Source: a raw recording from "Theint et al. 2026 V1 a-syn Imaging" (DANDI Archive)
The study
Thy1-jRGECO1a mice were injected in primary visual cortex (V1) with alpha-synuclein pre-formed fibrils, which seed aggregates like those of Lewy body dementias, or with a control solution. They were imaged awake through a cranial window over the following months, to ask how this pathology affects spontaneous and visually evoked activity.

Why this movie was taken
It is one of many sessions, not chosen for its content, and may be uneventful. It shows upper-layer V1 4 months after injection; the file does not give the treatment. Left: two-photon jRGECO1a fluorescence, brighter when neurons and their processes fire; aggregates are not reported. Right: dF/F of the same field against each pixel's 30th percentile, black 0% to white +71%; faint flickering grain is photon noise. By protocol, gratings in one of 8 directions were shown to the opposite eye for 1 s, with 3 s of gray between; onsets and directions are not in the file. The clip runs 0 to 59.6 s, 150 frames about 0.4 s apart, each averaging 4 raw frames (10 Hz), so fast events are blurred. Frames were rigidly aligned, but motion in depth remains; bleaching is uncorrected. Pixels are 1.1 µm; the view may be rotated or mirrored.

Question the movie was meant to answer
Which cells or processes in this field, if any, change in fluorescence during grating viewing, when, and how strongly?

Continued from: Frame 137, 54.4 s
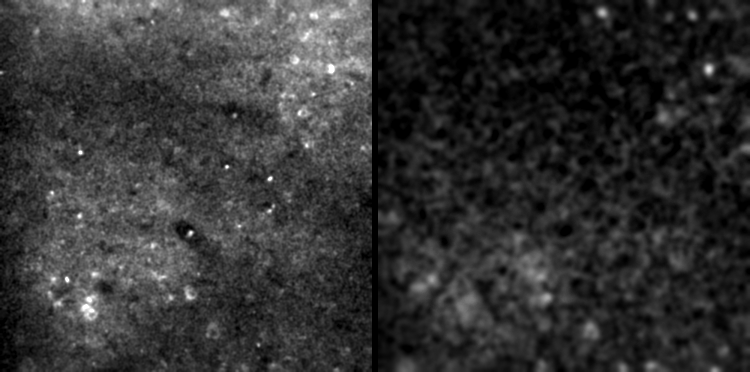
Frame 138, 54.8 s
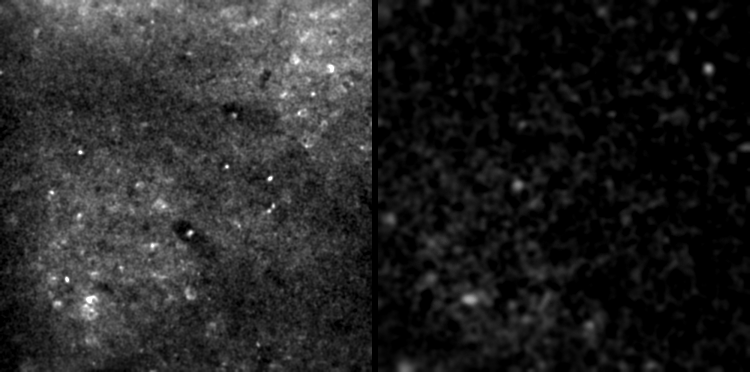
The shared activity around the cell-rich cluster ends within one 0.4 s step, leaving a weak remnant of about 4% on the cluster side while the far side returns to baseline. With a half-decay near 0.15 s in other Thy1-jRGECO1a mice (PMC6181368), calcium clearing from dendrites and axons once input stops is enough to explain this. Puncta, dark gaps and the vessel look the same as before, so no depth shift is needed.

The compact body beside the ring-shaped soma loses most of its signal with the neuropil, although that ring stays in view, so its calcium entry was brief. The cluster neuron that has repeatedly fired on this beat brightens a little more, to about 44%, as the neuropil falls, so its spiking outlasts the shared input, much as it did after 38.0 s. A small body also appears across the cluster-side neuropil and is probably starting to fire. The far-side soma stays raised, dimming only a little, which makes sustained firing plausible there too.

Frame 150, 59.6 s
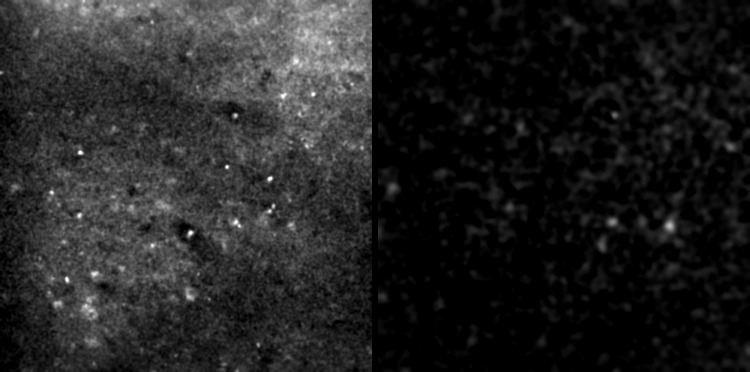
The network around the cell-rich cluster makes one last, weak shared response, and single cells dominate otherwise. The small body in the cluster-side neuropil stays bright to 55.6 s before largely fading by 56.4 s, consistent with brief spiking. The bright cluster neuron is already near baseline by 55.6 s.

At 57.2 s almost the whole field falls about 12% below baseline, including quiet regions, while puncta and dark gaps keep their relative contrast. A network-wide drop in resting activity or a change in blood volume could cause this, and a small depth shift is not excluded. Cluster neuropil is slightly raised, by about 4%, at 58.0 s, again on the 4 s beat, but rebound from that drop could contribute. A far-side soma reaches the display limit then and fades by 58.8 s, as a short burst would. The two bodies beyond the vessel brighten again at 59.2–59.6 s, once more a little over a second after the shared beat.

Overall, the clip supports sparse firing and a weak, variable response near the cluster that recurs at the grating interval in nearly every cycle. It says nothing about alpha-synuclein's effect.

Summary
In this patch of V1, Thy1-driven jRGECO1a reports calcium entering mainly excitatory neurons when they spike, while the neuropil pools signals from many dendrites and axons. Cluster neuropil rises together every 4 s: near 2, 6, 10, 14, 18, 22, 30, 34, 46, 50 and 54 s by about 7–18% (31% at 34 s), and by only 4–5% near 38, 42 and 58 s. Only the cycle near 26 s lacks a rise. Each rise usually fades within about 1–2 s.

Individual somata fire on different schedules. One cluster neuron fires strongly on this beat at 6.0, 10.0, 18.0, 38.0 and 42.4 s, reaching the +71% display limit in several, and more weakly in other cycles. Others ignore it: two neighbours reach the limit at 30.8–31.2 s, the ring-shaped soma below the probable vessel fires briefly at 36.0 s, and an outer-edge soma is bright at 40.0–41.6 s. Fixed puncta and dark gaps keep their place, and apart from a slight loss of contrast near 35.2 s show little sign of movement in depth. Field-wide dips of about 10–14% (3.6, 37.2, 57.2 s) remain unexplained. By 59.6 s the cluster is quiet.

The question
Partly. Grating onsets are not in the file, so no response can be assigned to a grating directly. But cluster neuropil rises at the grating interval in 14 of 15 cycles, by 4–31%, more than the rest of the field, and about a fifth of the brightest spots (32 of 146) are locked to the same 4 s cycle, most peaking with the neuropil. In a black-screen recording of another mouse the same comparison gave 2 of 108, near chance, and a grating recording of a third gave 23 of 96. Visual drive is therefore the likely cause, with direction preference or brain state perhaps setting its size. The best single-cell candidate is the cluster neuron bright at 6.0, 10.0, 18.0, 38.0 and 42.4 s. The ring-shaped soma's burst at 36.0 s probably falls in gray. Peaks above +71% are clipped, so the strongest responses are lower bounds. Direction preference and any effect of alpha-synuclein remain unanswered.

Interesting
1. Cluster neuropil rises in nearly every cycle while the bright somata change (14.0, 22.4 s). Local input may reach many processes yet drive few cells to spike. In other mice, V1 neuropil responded to gratings more reliably than neighbouring somata (PMC5519560). Fairly sure of the pattern, less of its cause. Test by aligning to grating onsets and imaging axons and somata with separate indicators.

2. Top-edge somata fire with the neuropil rises (10, 14, 30, 34, 46, 54 s), in changing combinations. They may prefer different directions or be recruited by arousal. Fairly sure of the association, since the fixed structures around them do not move. Test with grating directions, pupil and running recordings, and blank trials.

3. A small body across the vessel tends to light up about 1–2 s after the neuropil rise begins (23.2, 31.2–32.0, 35.2–36.8, 39.2, 44.0 s) and is low during it. It could be a cell that responds when the grating ends or is inhibited while it is on. Moderate confidence in the timing, low in the cause. Test with gratings of different durations, so that onset and offset responses separate.

